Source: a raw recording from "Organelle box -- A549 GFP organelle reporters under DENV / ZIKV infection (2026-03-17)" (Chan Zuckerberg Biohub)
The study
Live human A549 lung adenocarcinoma cells, each well carrying one GFP-tagged organelle marker, were imaged in 3D every 6 h on a spinning-disk confocal, either uninfected or with dengue or Zika virus. The collection allows markers and cell appearance to be compared between conditions. For this marker, the listed conditions are uninfected (wells A4, B4) and dengue (well C4).

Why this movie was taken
It is one uninfected control field from well A4; no virus was added. Two grey panels show the same field. Left: GFP-tagged SLC3A2, a plasma membrane marker, as a maximum projection that may not span the cells' whole depth, reduced in size, with gamma 0.7 and fixed contrast; the brightest parts can saturate. Right: label-free phase reconstructed from brightfield, one plane, so the panels need not show the same depth. Scale 0.353 µm per pixel. Only 5 frames, at 0, 6, 12, 18 and 24 h after the first; cells can move, divide or detach unseen between them. No correction for bleaching, drift or focus was added. Fields of one well may overlap and are not independent replicates. The field was not chosen for any event.

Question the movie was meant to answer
Without virus, what do cell number, shape, arrangement and the SLC3A2 signal do over 24 h, as a baseline for infected wells?

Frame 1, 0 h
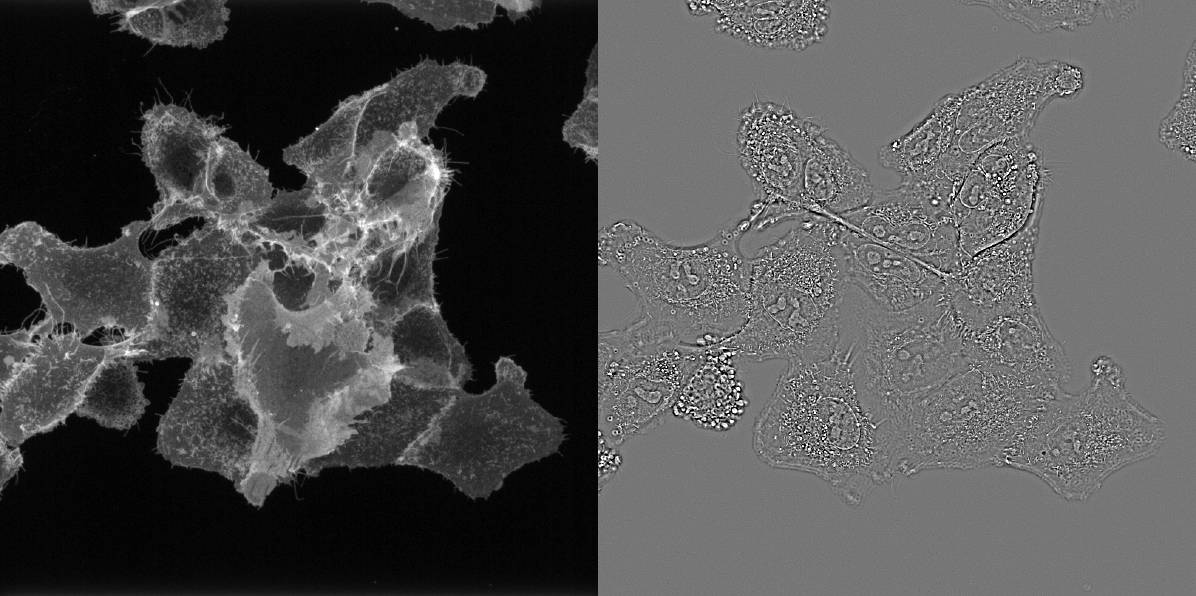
SLC3A2 (CD98hc, 4F2hc) is a single-pass glycoprotein that, in other work, pairs with light chains such as LAT1 and xCT, carries them to the cell surface for amino-acid exchange, and also binds β-integrins to support adhesion signalling [PMC10562705]. Its GFP tag therefore outlines the membrane of these A549 cells, epithelial-like lung carcinoma cells that spread, crawl, divide and form loose islands. With no virus added, the series probes how far growth and movement alone change shape, packing and signal over 24 h.

The cells are now well spread in a subconfluent island holding about 19 nuclei, a few of them probably paired in one cell, with bare substrate left to grow into. SLC3A2 covers their surfaces, including short microvillus-like projections, fine filopodia or retraction fibres at free edges, and strands where neighbours meet. One central cell overlaps its neighbours with a ragged lamella, whether above or beneath them a projection cannot show, so contacts do not stop cells from overlapping. Its margin is about twice as bright as its middle, probably because closely stacked membranes share an optical section, though higher expression may contribute.

In phase, most cells are flat interphase cells with clear nuclei and nucleoli. A compact, vesicle-filled cell at the island's left side may be stressed or poorly spread; one time point cannot say. No clear mitotic figure is visible.

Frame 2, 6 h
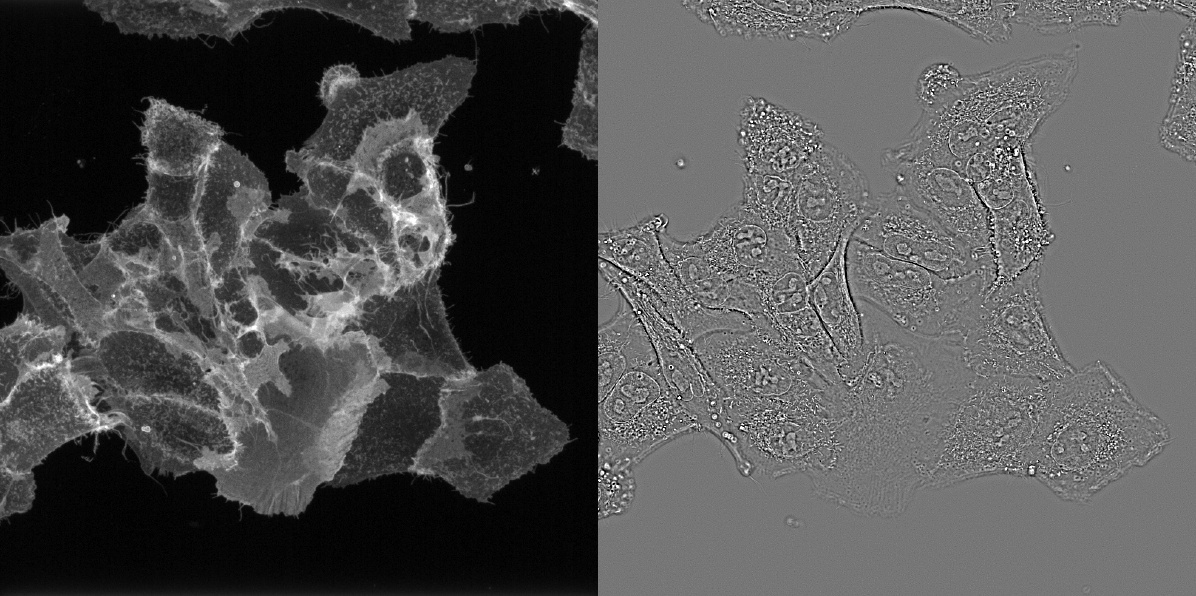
The island is remodelling by crawling and spreading, and its cells are packing more tightly without a clear loss of surface SLC3A2. Cells on the left have filled much of the gap beneath the upper-left pair, and narrow, spindle-shaped cells now wedge between flatter ones. Nuclei in the island rise from about 19 to about 27, mostly in this region, but six hours could hide either divisions or arrivals from outside the field.

The broad central cell, still with a single visible nucleus, has shifted its sheet toward the lower free edge, where it fans onto bare substrate; faint radial lines in phase there probably reflect actin bundles. Its SLC3A2 is brightest along the flank overlapping a neighbour, nearly twice as bright as the free fan, so stacked membranes probably add signal there. Yet the fan lies on bare substrate and is still about 1.5 times as bright as a typical free margin elsewhere in the field, so this cell probably also carries more tagged SLC3A2 than most, although a thin lamella that brings both membranes into one section would add to it.

The compact vesicle-filled cell is no longer recognisable; it may have spread, moved or detached.

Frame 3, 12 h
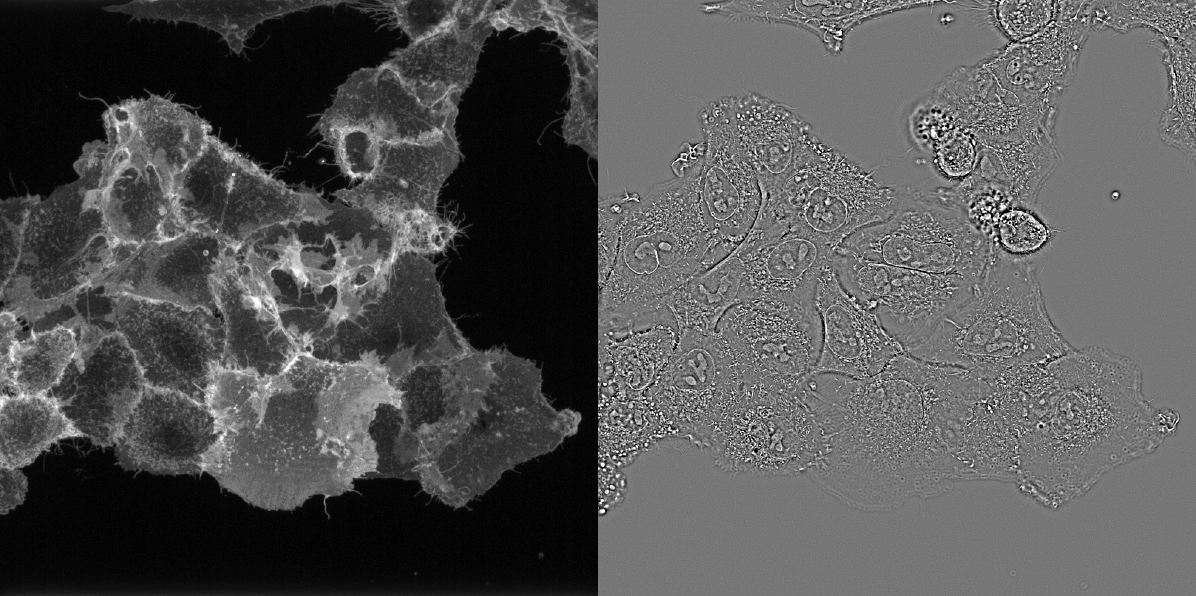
The island is knitting into a more continuous epithelial-like sheet. The spindle-shaped cells that crowded the left side have given way to broader, polygonal neighbours meeting along SLC3A2-rich seams, probably as spreading and adhesion replace some of the ragged overlap, which persists in the interior. The upper arm has joined the colony above, while the lower margin has barely advanced, so these cells are rearranging more than expanding outward; covered area grows only from about 54 to 58% of the field.

Three compact, phase-bright cells now stand out: one on the right flank, one on the upper arm's inner side and a larger round one, about 20 µm across, at the top. Rounding before mitosis is plausible, especially for the round one, but no metaphase plate or cleavage furrow is clear. The first two are each pressed against a granular, bubbly body, which could be a sister from a recent division or a blebbing or dying cell. The compact cell on the arm shows SLC3A2 as a ring, as expected where optical sections cut a tall cell.

The broad cell still shows one nuclear outline, and its free fan is about 1.7 times as bright as a typical free margin, as expected of higher expression, though closely spaced upper and lower membranes in the thin lamella may contribute. Beside it, the neighbour that had one nucleus now seems to be two, each with nucleoli, so it has probably divided.

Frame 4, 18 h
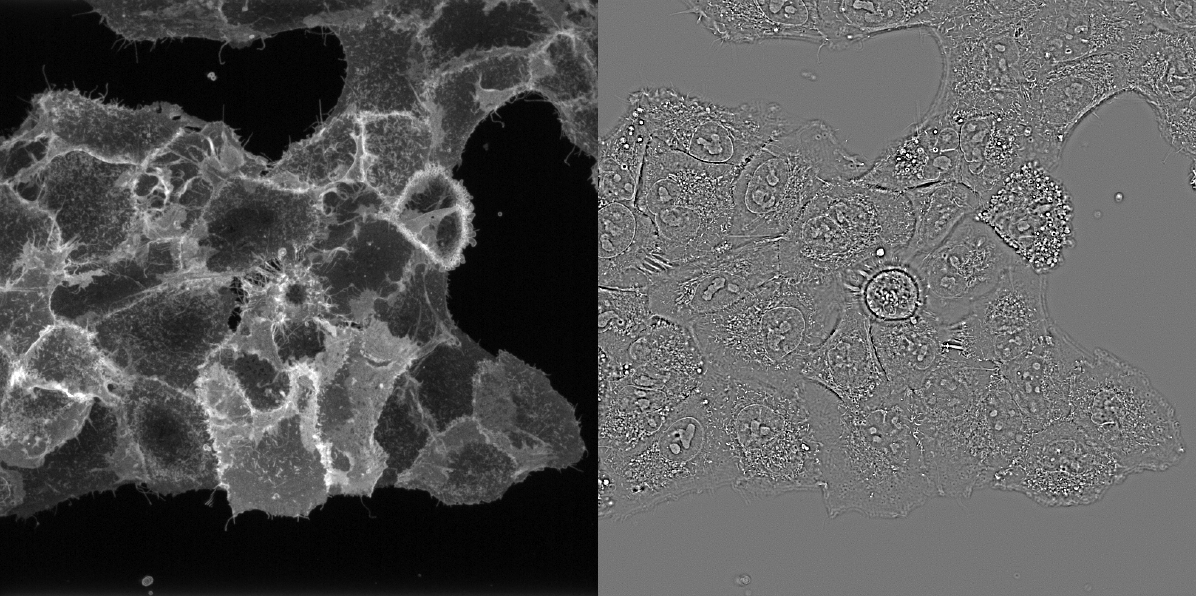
The island is closing its gaps, and cell division is now adding to the crowding. The cell at the island's lower right tip, bounded on most sides by bare substrate, held one nucleus and one undivided membrane at 12 h; two cells with their own nuclei now lie there, split by an SLC3A2-rich seam. The broad cell's area likewise holds two bright territories with a nucleus each and an SLC3A2-rich border between them, best explained by division with inherited high expression, although rearranged overlap could mimic it. Neither division was caught in progress.

The upper arm has broadened into a multicell bridge with clear nuclei, and cells have filled much of the notch between it and the main sheet; covered area rises from about 58 to 68% of the field.

Inside the sheet, one cell has rounded up to about 18 µm, showing a sharp phase ring and a fringe of SLC3A2-lined fibres still tethering it across small gaps to its neighbours. Retraction fibres around a round cell fit mitotic entry, in which focal adhesions are dismantled as the margin retracts [PMC9106588], but no chromosome plate is clear. Its dark centre suggests the projection misses its raised top.

The compact cells on the right flank and arm are no longer recognisable. A larger, granule-packed body with a bright rim and dividing band now bulges at the flank; it could be a respreading pair or stressed cells.

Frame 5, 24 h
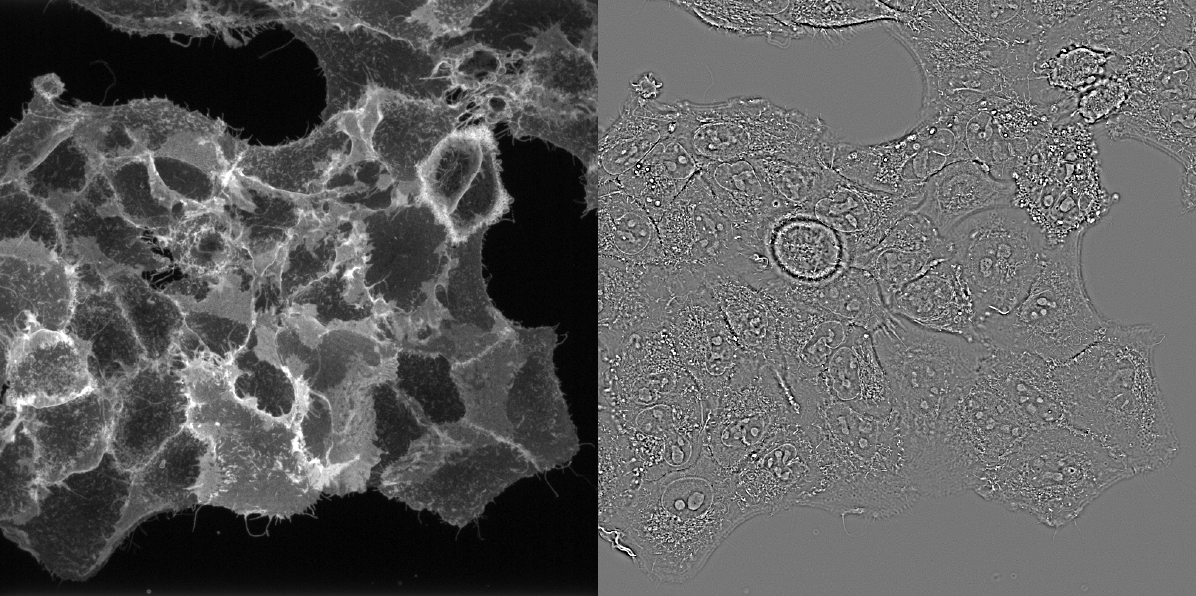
The colony is still growing denser while keeping abundant surface SLC3A2, the expected baseline for uninfected cells. The island now holds about 40 nuclei, roughly twice the 19 or so at the start, through division and probably some arrivals. At the lower left a cell has spread onto bare substrate.

A large round cell, about 22 µm across, sits a little away from the 18 h one, where a flat, prominently nucleolated cell lay before. Since mitosis averages about 45 min in human and mouse lines [PMC5077699], this is probably a second cell rounding up, and smaller cells near the first site could be its daughters. At the upper right, where one flat cell with a single visible nucleus lay at 18 h, two compact bodies of similar size now press together along a cleft amid SLC3A2-rich retraction fibres. They are probably sisters in or just after cytokinesis, the closest to a division in this field, though their scalloped outlines leave blebbing possible.

The granule-packed body on the right flank has persisted, now with two nuclei on either side of a thin SLC3A2-lined partition, favouring a living pair, perhaps sisters, over dying cells.

Ragged sheets and fibres still overlap throughout the interior, so closer packing has not made this a simple seam-bounded sheet. The bright territories persist, each with its own nucleus, consistent with stable differences in expression, though overlap still contributes.

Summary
SLC3A2 partners amino-acid transporters and binds β-integrins in other work. Here its GFP tag outlines A549 membranes, letting crawling, spreading and rounding be followed without virus.

At 0 h, an island with about 19 nuclei is well spread, ragged and partly overlapping. By 6 h, cells have filled the left-hand gap, with narrow cells wedged between flatter ones, while the broad, bright central cell fans toward the lower free edge. By 12 h, many cells are broader and polygonal, the upper arm has joined the colony above, and compact, phase-bright cells stand on the right flank, the arm and at the top. By 18 h, that arm is a multicell bridge, a rounded cell inside the sheet is tethered by SLC3A2-lined fibres, probably in mitosis, and two cells now occupy both the lower right tip and the broad cell's area, where one lay before. At 24 h, about 40 nuclei crowd the island, another cell is round, a closely apposed pair at the upper right is probably finishing division, and the lower-left edge has advanced. SLC3A2 remains on cell surfaces throughout, strongest at seams, fibres and overlaps. No division was seen from start to finish.

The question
The movie answers partly. Without virus, nuclei in the island roughly double (about 19 to 40) and covered area grows from about 47 to 76% of the field. Division supplies at least part of this: at the lower right, against bare substrate, three nuclei at 6 h become six by 18 h, though arrivals from outside the field probably add elsewhere. Most cells remain flat and adherent, a few round up (12, 18 and 24 h), and none clearly dies, although unseen losses are possible. A loose island becomes a denser, joined sheet, mainly from 12 h onward, with bare substrate remaining. With the display gamma undone, the median SLC3A2 signal over covered area stays within about 6% of its starting value, with little saturation, and its pattern follows contacts and overlaps. Two other uninfected fields, one from each well, also fill in, and their median signal rises by about a quarter. Limited projection depth, cell overlap and uncorrected bleaching or focus still prevent reading this as expression per cell. One field cannot show any dengue effect.

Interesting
1. The broad cell's free fan is about 1.5 to 1.7 times as bright as other free margins at 6 and 12 h, and by 18 h its area holds two bright territories with a nucleus each. This is probably high SLC3A2-GFP expression passed to daughters, with stacked membranes adding at the overlaps. Confidence is fairly high for persistent brightness and moderate for division and inheritance. Frequent imaging with a nuclear marker, plus full-depth membrane-normalised intensity, would test it.

2. SLC3A2-rich sheets and fibres cross the interior even as cells pack together (0 to 24 h). Cells may keep crawling over or under one another, with incomplete contact inhibition. Overlap is fairly certain, but its order and cause are not. Mosaic two-colour membrane labels, full z-stacks and E-cadherin staining would show who overlaps whom.

3. The granule-packed body on the right flank persists from 18 to 24 h, with two nuclei either side of an SLC3A2-lined partition at 24 h, near where a compact cell pressed against a granular body at 12 h. It could be a slowly respreading sister pair, or stressed cells rich in vesicles or lipid droplets. Confidence is low. Imaging every few minutes with lipid, lysosome and caspase reporters would distinguish these.

